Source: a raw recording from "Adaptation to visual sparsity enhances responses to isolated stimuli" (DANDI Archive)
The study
The authors image genetically targeted neurons of the motion-vision pathways in living, head-fixed Drosophila by two-photon microscopy while the fly views light and dark patterns. They ask whether and how these neurons adapt to stimulus sparsity, that is, whether contrast changes are rare and isolated or dense.

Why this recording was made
It is one of many covering ON- and OFF-pathway cell types, and was not chosen for what it shows. Tm1 neurons (OFF-pathway medulla cells) express GCaMP6f (brighter = more calcium) in a female, 2-7 days old (w+; R41G07AD UASGC6f; R74G01DBD +). One optic-lobe plane. Top: fluorescence, fixed contrast. Bottom: change from each pixel's median in this clip (grey none, white brighter, black dimmer). One minute from 7.2 min into a 13 min recording; 195 frames, each averaging 4 raw frames, about 0.31 s apart at the stated 13 frames/s (the file also lists a conflicting rate of 3). Background subtracted, smoothed, enlarged 2x; no motion or bleaching correction added to the authors' alignment. Stimulus identity and times are not recorded; scale unknown; orientation may be rotated or mirrored. Speckle is photon noise; paired black and white edges may be tissue motion, faint stripes stray stimulus light.

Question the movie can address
Does Tm1 calcium change during this minute, and if so where, when and in which direction?

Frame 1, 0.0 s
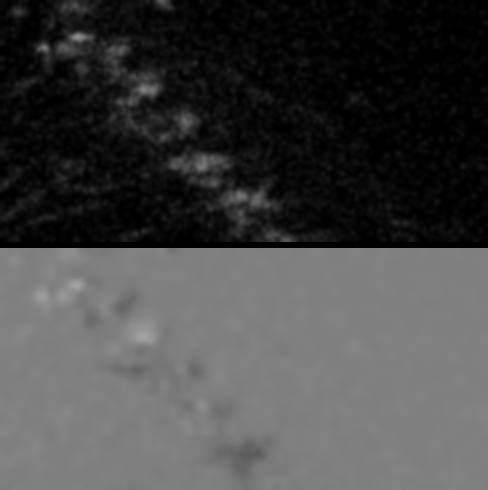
Tm1 neurons carry OFF signals through the fly's motion pathway. From other work, there is roughly one per medulla column, so neighbouring cells view neighbouring points in space. Each takes excitatory input, largely from the lamina neuron L2, in the outer medulla and sends a cholinergic axon to the lobula, where it helps drive the direction-selective T5 cells. Darkening depolarizes Tm1 and calcium enters through voltage-gated channels; GCaMP6f reports this rise with some smoothing in time. The experiment asks whether this response is rescaled when contrast changes are rare rather than dense.

Here the labelled Tm1 processes form a discontinuous oblique band of patches, probably column-sized arbors or terminals aligned within one layer. Which layer, and whether each patch is a single cell, cannot be told from this plane.

Calcium appears uneven along the band: several patches toward one end sit above their own median for the minute, while a cluster near the other end sits below it. That suggests columns at different points in their responses, as expected if they see different local luminance, rather than one shared state. Slight tissue displacement could account for some of the adjacent light and dark spots, and one frame cannot show whether any signal is rising or falling.

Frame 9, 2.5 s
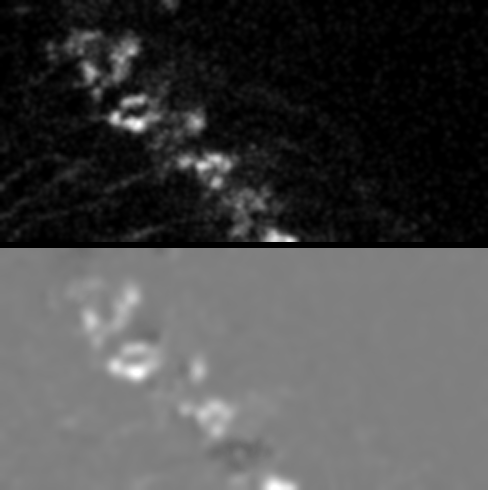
Tm1 calcium rises in a staggered sequence along the band, so neighbouring columns are being driven at different times. The end patch and the thin neurite reaching it brighten first, by 0.3 s, stay high for about a second, then fall back by 2.5 s. The adjacent pair of arbors rises from about 0.9 s, and the ring-like arbor beyond it builds from 1.2 s and is strongest at 2.5 s. The loop-shaped arbor beyond the ring responds more weakly, from 1.8 s. The intermediate cluster after it and an arbor at the plane's edge brighten last, at 2.5 s, while the farther cluster between those two only flickers near its median.

Because the medulla is retinotopic, this order would fit darkening that moves across neighbouring points in space, though separate local dark events could also produce it. Thin neurites beside the band brighten transiently around 1.2 s, perhaps calcium in connecting processes. Some arbors change outline over the first 1.5 s, so a focal shift may contribute, but the view then holds steady while the ring and intermediate cluster go on rising.

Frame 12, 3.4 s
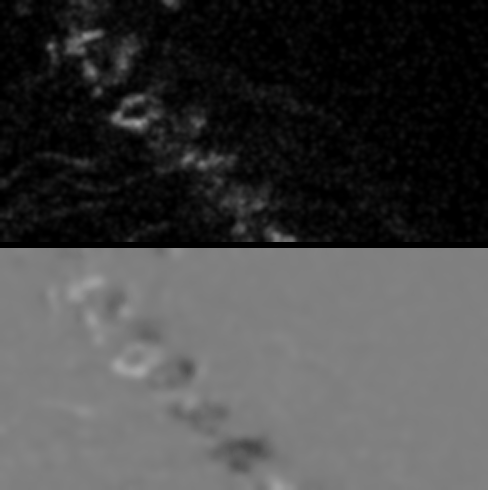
Tm1 calcium now falls along nearly the whole band, and the columns lose their signal much more in step than they gained it. The ring-like arbor peaks at 2.8 s, then fades but stays above its median. The adjacent pair and the arbor at the plane's edge drop mainly between 2.8 and 3.1 s. The loop beyond the ring and the intermediate cluster end below their medians, and the farther cluster sinks further below its own.

Such a shared decline would fit a loss of OFF drive across many columns: Tm1 would repolarize, calcium channels close, and calcium be cleared, with GCaMP6f decay adding a lag. The scene may have brightened, but it need not have: in other work L2 responds to a darkening step only transiently and returns to baseline while the dark persists [PMC8967382]. The stimulus is unrecorded, so the two cannot be separated. Thin neurites also shift in visibility, suggesting some tissue movement, but the ring dims while largely keeping its outline, which favours a real calcium fall there.

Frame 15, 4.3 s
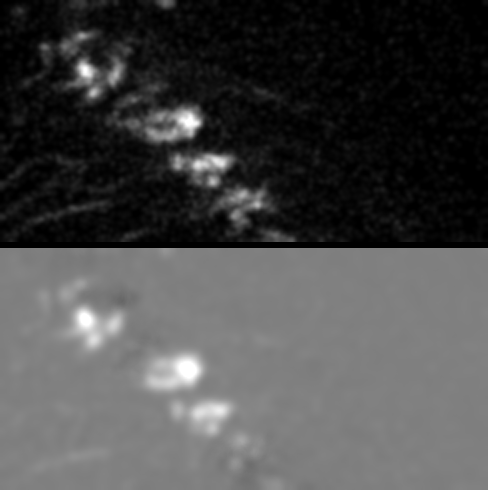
Tm1 calcium surges again in much of the band, probably because a new darkening restored L2-driven excitation and reopened voltage-gated calcium channels. The decline bottoms out by 3.7 s. The adjacent pair is clearly above its median by 4.0 s, brightest in one compact spot, while the arbor beyond the ring and the cluster after it climb from below their medians to near them, then jump by 4.3 s. The farther cluster recovers more weakly, and the arbor at the plane's edge stays faded.

The ring-like arbor instead keeps fading as its neighbours rise. Both were visible together at 4.0 s, so the new bright loop is the next arbor, not the ring displaced. This opposite behaviour argues for local drive rather than one shared signal. It also complicates a simple sweep, since the ring is skipped; separate local dark events, or a ring arbor still recovering from its earlier response, are possible. Thin neurites swap visibility, so some focal shift persists, but the clusters brighten in place.

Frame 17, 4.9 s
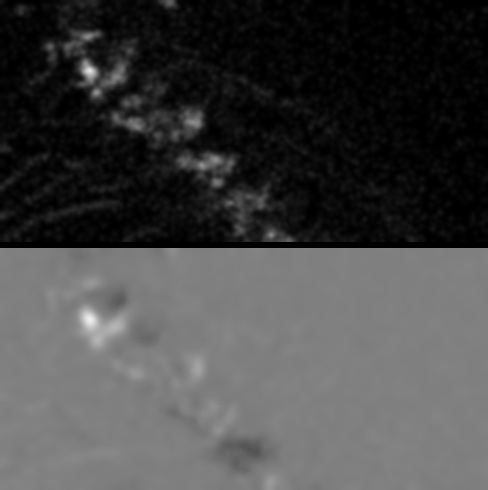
The second Tm1 surge is brief in most columns: calcium falls from its 4.3 s level in the arbor beyond the ring and the cluster after it, and by 4.9 s both are near their medians apart from small residual spots. The farther cluster, which had recovered only weakly, drops below its median. A fall within about 0.6 s is compatible with GCaMP6f clearance after the OFF drive ended, perhaps because those points in the scene brightened again, though rapid adaptation is not excluded.

The adjacent pair outlasts them. Its compact spot is still strong at 4.6 s and only moderately weaker at 4.9 s, despite rising first. With the same indicator in every cell, this points to longer local darkening or a larger calcium load there. The ring region shows no matching rebound, with part of it below its median, while the plane-edge arbor keeps a small bright spot.

Slight displacement blurs some outlines, but would not readily produce such unequal decay.

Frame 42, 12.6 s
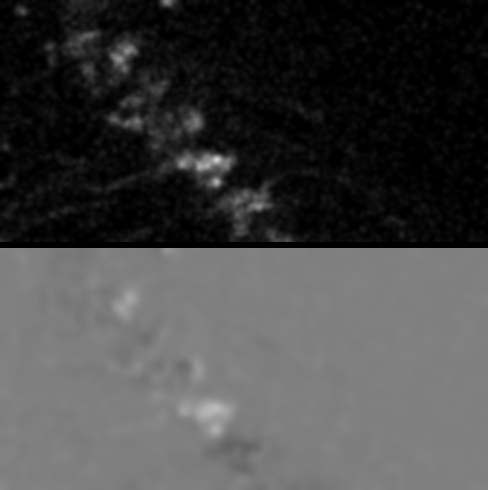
Tm1 calcium first settles to a low level, then returns as separate responses in one or two arbors at a time, which suggests OFF drive became more local. By 5.8 to 6.2 s the pair's compact spot has lost its signal and every column lies below its median. The loop beyond the ring is the first to respond, from 7.4 to 8.6 s and strongest on its outer side, at about a third of its earlier surge.

The farther cluster, low since the second surge, regains its median by 9.8 s and responds clearly at 10.5 s while most other arbors are dim; a bright spot remains in its lower lobe at 11.4 s. The loop is then driven again from 11.7 s, and the intermediate cluster joins it from 12.3 s. By 12.6 s the loop has faded, the intermediate cluster is still strong, the farther cluster is again below its median, and the pair's inner arbor is modestly raised.

Probably L2 excites different columns at different moments as local points darken. The loop and clusters brighten across existing outlines, arguing against displacement alone. Without stimulus timing the low phase cannot be assigned to adaptation.

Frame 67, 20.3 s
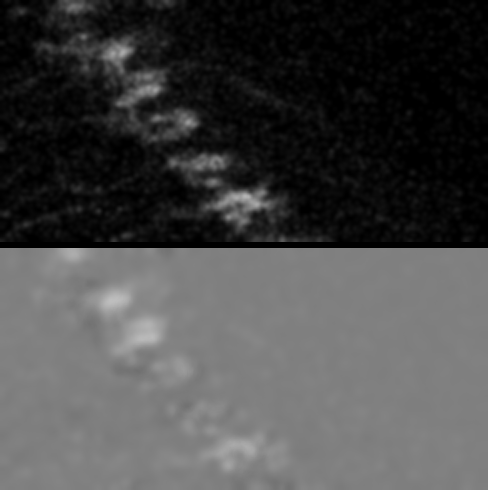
Tm1 columns now alternate between shared lows and responses in changing groups of neighbours. By 13.8 s the loop, intermediate cluster and farther cluster are all below their medians; the lower part of the farther cluster flares briefly at 14.5 s, and by 15.7 to 16.3 s every column is low. At 16.6 s these three rise together as the ring and adjacent pair stay low. By 17.5 to 17.8 s the farther cluster is brightest and the loop still raised, while the intermediate cluster between them has faded, so their calcium separates again. The pair's inner arbor takes a turn at 18.5 s.

At 19.1 s the whole band is low, yet the larger arbors keep recognizable outlines, favouring lost calcium over lost focus. The loop and ring region then jump together by 19.7 s, and the pair and farther cluster follow at 20.0 to 20.3 s as the loop fades.

Probably the lows mark a loss of L2 drive across many columns, and patchy darkening restores it in different ones. Strong recovery within about 0.6 s argues against lasting adaptation or bleaching as the cause of the low. The ring region's changed outline allows some displacement.

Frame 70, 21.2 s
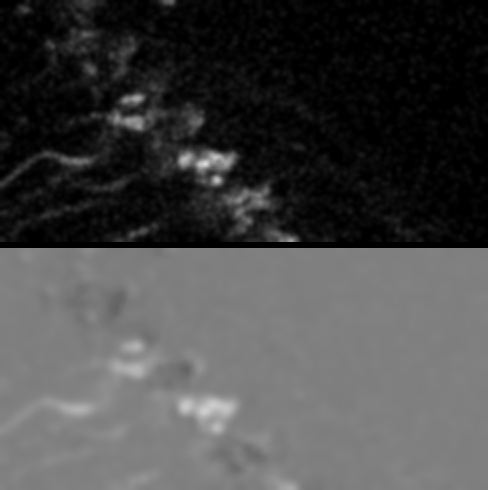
Tm1 activity hands over between neighbouring columns, again pointing to local OFF drive. The brighter of the pair falls from 20.3 s and ends below its median. The arbor beyond the ring brightens at its outer end at 20.6 s, then fades. The farther cluster peaks at 20.9 s and drops below its median by 21.2 s, just as the cluster before it surges. Both clusters keep recognizable outlines, so their opposite changes favour calcium over movement. Probably L2 excitation is withdrawn from one column as darkening reaches its neighbour. The order is not a simple sweep, since the farther cluster peaks before the nearer one.

The ring region is less certain: its broad signal fades, then two compact spots strengthen by 21.2 s. Several roughly parallel neurites emerge from 20.6 s, one especially strongly. Their joint appearance suggests a focal shift that could expose different parts of the ring region, although calcium entering those neurites may contribute.

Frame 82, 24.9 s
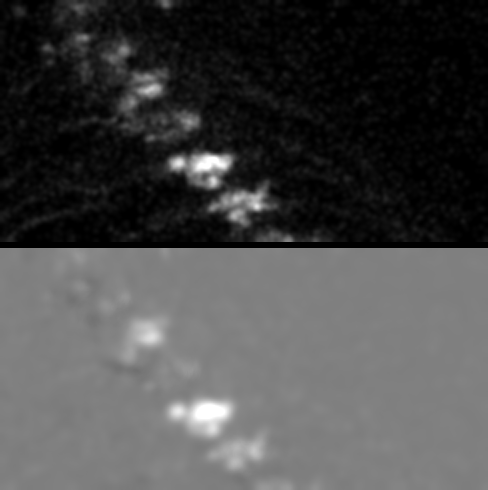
Tm1 columns keep responding in changing combinations, and one column is driven repeatedly with little loss of strength. At 21.5 s much of the band responds at once: the ring-like arbor is nearly as strong as at 2.8 s, with the loop and both clusters also raised, while the pair stays low. Several neurites are also clear then, so a focal shift may add to it.

The intermediate cluster dips at 21.8 s, peaks at 22.8 s, fades to a weak signal by 24.3 s, then surges within one frame at 24.6 s to nearly 90% of its previous rise. That argues against strong cumulative adaptation in this cell over these few seconds, though unknown stimulus contrast limits the inference.

The pair's inner arbor follows a slower course: it leaves its low by 22.2 s, peaks at 23.7 s while that cluster is already fading, with the end patch following at 24.0 s, and is near its median by 24.9 s. Such separate timing fits L2 drive that is prolonged or repeated at one point in space.

Around 24.3 s most other columns are low; within 0.6 s both clusters and part of the ring region rise, probably as darkening returns across several columns. The clusters brighten in place, favouring calcium.

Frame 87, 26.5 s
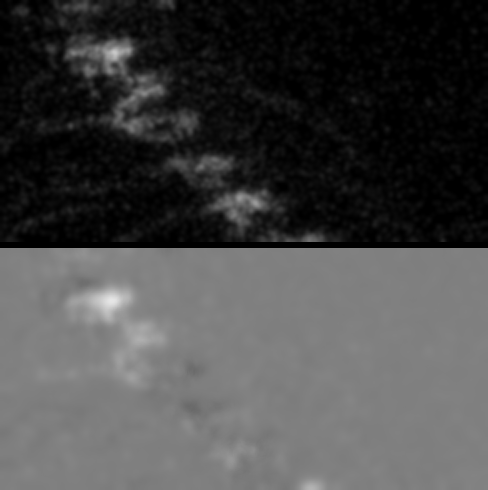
Tm1 activity shifts from the two clusters to the opposite end of the band, probably because darkness leaves one patch of visual space as another darkens. The cluster before the farther one holds its surge through 25.2 s, drops sharply by 25.5 s and is near or slightly below its median by 26.5 s. The farther cluster peaks from 25.2 to 25.5 s and fades more gradually, staying slightly raised. With the same indicator in both, this probably reflects later or longer L2 drive to the farther column.

The ring region loses its patch by 25.8 s, and the pair is also low by 26.2 s. Within a single frame, both arbors of the pair brighten together at 26.5 s, with a weaker rise in the ring region and the inner end of the arbor beyond it. A compact spot also appears in the plane-edge arbor, so the new drive is not confined to one end. The ring's changed outline still allows some focal shift, but the pair's abrupt rise across its breadth favours calcium entry.

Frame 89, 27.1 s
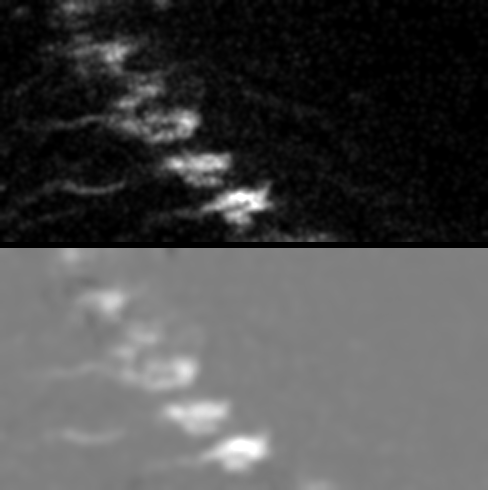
Nearly all the Tm1 columns in the band are now recruited within about 0.6 s, but not simultaneously, probably because widespread darkening reaches their L2 inputs at slightly different moments. The farther cluster jumps from near its median to by far the strongest signal at 26.8 s, then partly declines. The brighter of the pair and the ring region also peak then and are fading by 27.1 s, while the arbor beyond the ring and the cluster before the farther one are still rising. Activity thus reaches the middle after both ends, again unlike a single sweep, and the move to the opposite end was only momentary.

A neurite joining the farther cluster brightens with it, and others running toward the arbor beyond the ring and the intermediate cluster become clearer as those arbors respond. This pairing strengthens the case for calcium entering neurites too, although the curved neurite's abrupt appearance could still include a focal shift. The farther cluster's rise within its existing outline favours calcium entry.

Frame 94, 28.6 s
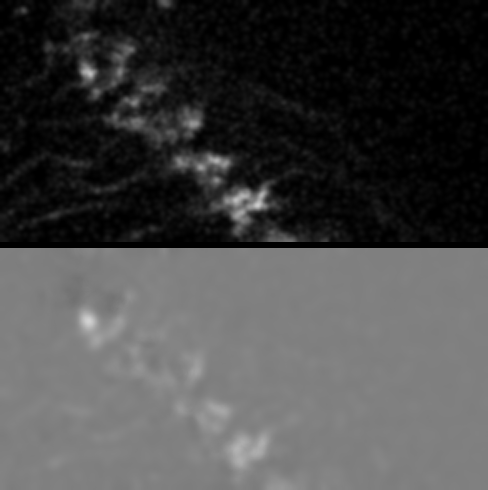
The shared Tm1 response breaks up within about 0.3 s, and the farther cluster is then driven strongly again while its immediate neighbour is not. By 27.4 s calcium has dropped in both clusters and the loop beyond the ring, probably as OFF drive is withdrawn from many columns. The farther cluster stays low through 27.7 s, rises at 28.0 s, peaks at 28.3 s and is falling again by 28.6 s. The intermediate cluster keeps fading to near its median by 28.0 s and recovers only slightly. The outer side of the loop, however, peaks with the farther cluster at 28.3 s, so columns on either side of a quiet one respond together, which suggests separate dark points. The farther cluster's second large response so soon after the first argues against strong rapid adaptation in that column.

In the pair, signal peaks on one side at 27.7 s, then in a compact spot on the other at 28.6 s, though changing outlines allow a focal shift.

The curved neurite is strongest around 27.4 to 27.7 s and visibly reaches the intermediate cluster at 28.0 s, as that cluster dims. This mismatch weakens my earlier case for shared calcium entry in that process and favours focal movement, although slower neurite calcium remains possible.

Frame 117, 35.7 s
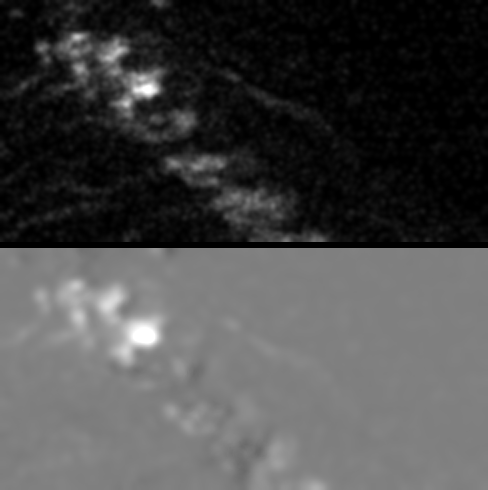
Tm1 drive moves from the farther cluster to the opposite end of the band and then passes back along it. The farther cluster makes a third large response in about 2.5 s, at 29.2 s, and by 29.8 s the intermediate cluster and the loop's outer side are raised with it. By 31.1 s it is below its median, while the pair responds very strongly and the ring more weakly. The loop then surges at 31.4 to 31.7 s, the ring region peaks at 31.7 s, and the intermediate cluster revives to a peak at 32.3 to 32.6 s as the pair fades; the farther cluster stays low throughout. By 33.2 s most columns are low. The view is steady over this passage, so darkness crossing neighbouring points in space would explain the order well, although separate local events could coincide.

A second start at the same end is less orderly. One side of the pair brightens at 34.5 s together with the intermediate cluster, then an intense spot appears in the ring region at 35.7 s. Smeared outlines from 34.5 s and a newly clear long neurite suggest tissue movement, so the last ring spot may be partly displacement; its intensity still favours calcium entry.

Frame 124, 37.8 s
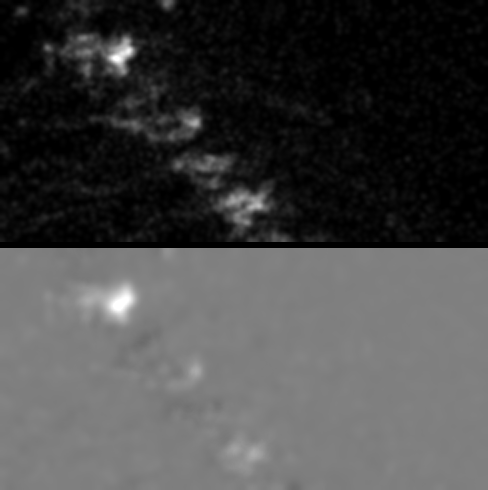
Tm1 activity stays centred on the pair's end of the band, while weaker signals appear further along it in order. The ring region's intense spot drops by 36.0 s in a little-changed outline, which strengthens the case that it was mainly calcium. The loop beyond the ring then brightens at 36.3 s, dips, and is raised again at 37.2 s. The intermediate cluster rises slightly at 37.2 to 37.5 s, and the farther cluster, below its median until then, rises slightly at 37.8 s. These last two rises are only about a tenth of what each cluster can reach.

Darkness crossing successive points would probably excite their L2 inputs in this order, but such small signals are weak evidence for a sweep. The pair does not fit one in any case: it and the end patch are strong at 36.6 to 36.9 s, the inner arbor fades by 37.5 s, then surges within one frame at 37.8 s, suggesting renewed local drive and little lasting adaptation.

The long curved neurite fades, so some focal movement continues, but these arbors change largely within recognizable outlines.

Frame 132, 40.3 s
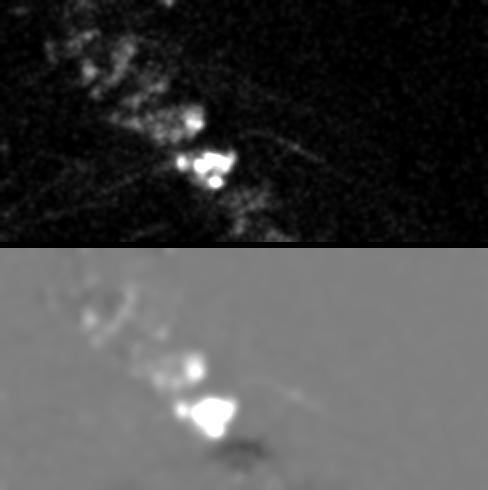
Tm1 drive concentrates in the intermediate cluster and withdraws from its neighbour. The farther cluster is still raised at 38.2 s, but by 38.8 s it is near its median just as the intermediate cluster jumps. The intermediate cluster eases at 39.1 s, stays raised, then surges between 40.0 and 40.3 s across its existing outline. Probably a second darkening reached its L2 input before calcium from the first had cleared; GCaMP6f's steep calcium dependence would exaggerate the summed response. Again, a recent response did not weaken the next.

The farther cluster is below its median from 39.1 s, but less far below than in the shared low around 6 s. Missing OFF drive is therefore enough to explain it, with no need for active suppression by its neighbour's response; in other work Tm1 terminals gave no calcium response to bright bars [PMC8371135].

The loop beyond the ring brightens at 39.4 s, dips, and rises again with the surge, so the two columns probably share some drive. The pair's response decays by 39.1 s. Its rearranged outline at 40.3 s, with a curved neurite appearing, suggests a focal shift, but hardly one that explains the cluster's surge.

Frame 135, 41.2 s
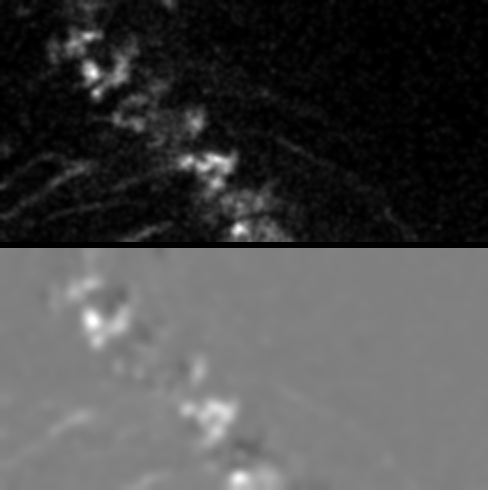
Tm1 drive leaves the middle of the band while both ends become active, probably because darkness lifts from one part of visual space as separate points darken elsewhere. The intermediate cluster loses calcium stepwise from 40.3 s but stays above its median at 41.2 s. The loop beyond the ring holds its signal through 40.6 s, then falls nearly to its median apart from one spot. Their overlapping declines again suggest partly shared input, and GCaMP6f decay would prolong both.

At the opposite end, the end patch jumps at 40.6 s and then eases, while the pair's compact spot rises at 40.9 s and strengthens by 41.2 s. This could be darkness moving inward, but the plane-edge arbor's spot grows over the same two frames, so a single sweep does not explain everything. The farther cluster partly recovers.

Several parallel neurites sharpen together by 41.2 s, suggesting a focal shift. It may exaggerate the last changes, but the intermediate cluster was already dimming within a stable outline.

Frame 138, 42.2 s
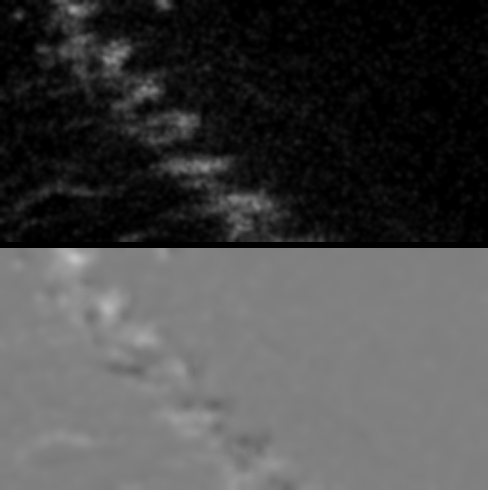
Tm1 calcium falls across the whole band, so the activity at its two ends was brief and the columns share another low. Most of the drop comes by 41.5 s: the pair's compact spot and the plane-edge spot lose much of their signal, and the intermediate cluster continues its decline. By 41.8 s nearly every column is near or below its median, with the farther cluster lowest. Probably L2 drive was withdrawn across these points, leaving calcium to be cleared within GCaMP6f's decay time.

Blurred arbors and fading neurites at 41.5 s suggest that tissue movement exaggerates the first step. By 41.8 s, however, the intermediate cluster has regained much of its outline while staying dim, favouring real calcium loss.

The modest patches near the pair and ring at 42.2 s are weak evidence for renewed drive: outlines are smeared and displaced, with paired light and dark edges. A patch at the plane's margin beyond the end patch rises more clearly, but it probably includes tissue moving into view.

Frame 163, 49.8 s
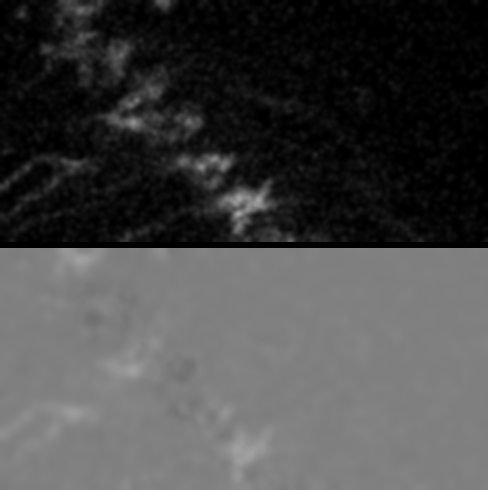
Tm1 columns leave the shared low almost at once, first together and then as a mosaic. By 42.5 s the intermediate cluster responds most clearly among the main arbors, with smaller rises in the loop, ring region and pair, and the pair's inner arbor and ring region peak at 43.1 s as that cluster fades. The patch at the plane's margin is brightest of all from 42.5 to 43.1 s, but tissue has shifted and brought it into view, so its calcium is uncertain. Most columns are low again by 44.0 s, and several rise moderately at 44.9 s.

At 47.4 s the pair, the loop beyond the ring and the farther cluster are all bright, whereas the intermediate cluster is below its median and the ring region is weak. These three fade by 48.6 s and rise together again at 49.2 s, with the intermediate cluster still low. A mosaic repeated with the same members suggests separate dark points exciting different L2 inputs, rather than one broad dark area.

At 49.8 s only the farther cluster keeps a moderate signal, as the pair sits slightly below its median. The signal at the inner end of the loop is less secure, because outlines have changed and two neurites have sharpened.

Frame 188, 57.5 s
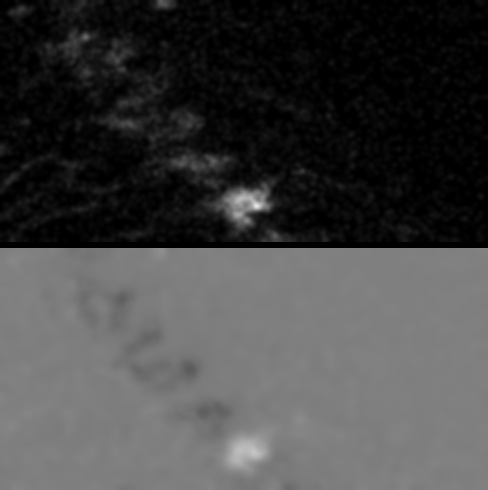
Tm1 drive alternates between the two ends of the band, then engages both before another shared low. The farther cluster builds to a strong signal at 52.0 s, with its attached neurite, and holds much of it to 52.6 s while the loop's outer side is modestly raised. It has dropped near its median by 53.2 to 53.5 s, just as the end patch and its own neurite turn bright. The farther cluster then recovers by 53.8 s, and the two stay raised with fluctuations until both peak at 55.7 s, with a weaker signal in the ring. Between them the loop and pair lie near or below their medians, so opposite ends are active around a quiet middle, probably from separate dark points.

Both ends collapse within 0.6 s, and by 56.3 s every column is below its median, probably because L2 drive ended and calcium was cleared.

The farther cluster alone returns at 57.2 to 57.5 s, brightening across its breadth without a matching dark edge, which favours calcium entry over displacement. Probably a small dark region now reaches its L2 input alone. Its return argues against bleaching or lasting adaptation there. Several neurites sharpen from 54 s, so a focal shift may add to the end patch and ring.

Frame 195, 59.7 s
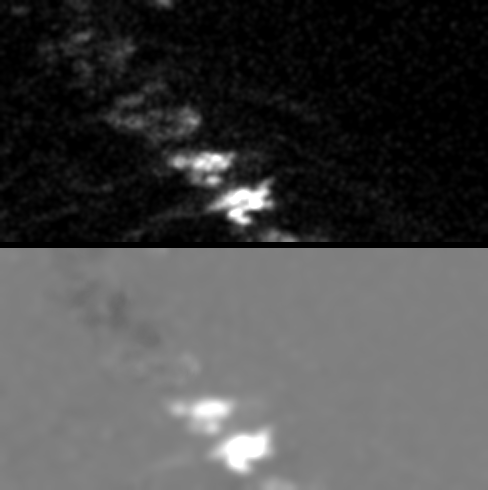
Two neighbouring Tm1 columns are now driven together, probably because one dark event covers the points that both view. The farther cluster first peaks alone at 57.8 s, then loses calcium to a weak residual by 59.1 s, while the intermediate cluster stays below its median. Both rise in the same frame, at 59.4 s, and strengthen further by 59.7 s within recognizable outlines, favouring calcium entry over displacement. The loop beyond the ring gains a modest signal slightly earlier, by 59.1 s, but does not share the surge, and the pair and ring region stay low, so the drive is confined to one end of the band.

The farther cluster's second response is about half as large again as its first. Residual calcium and GCaMP6f's steep dependence could enlarge it, but there is no sign of response fatigue. Its attached neurite brightens with it, which fits calcium entry there.

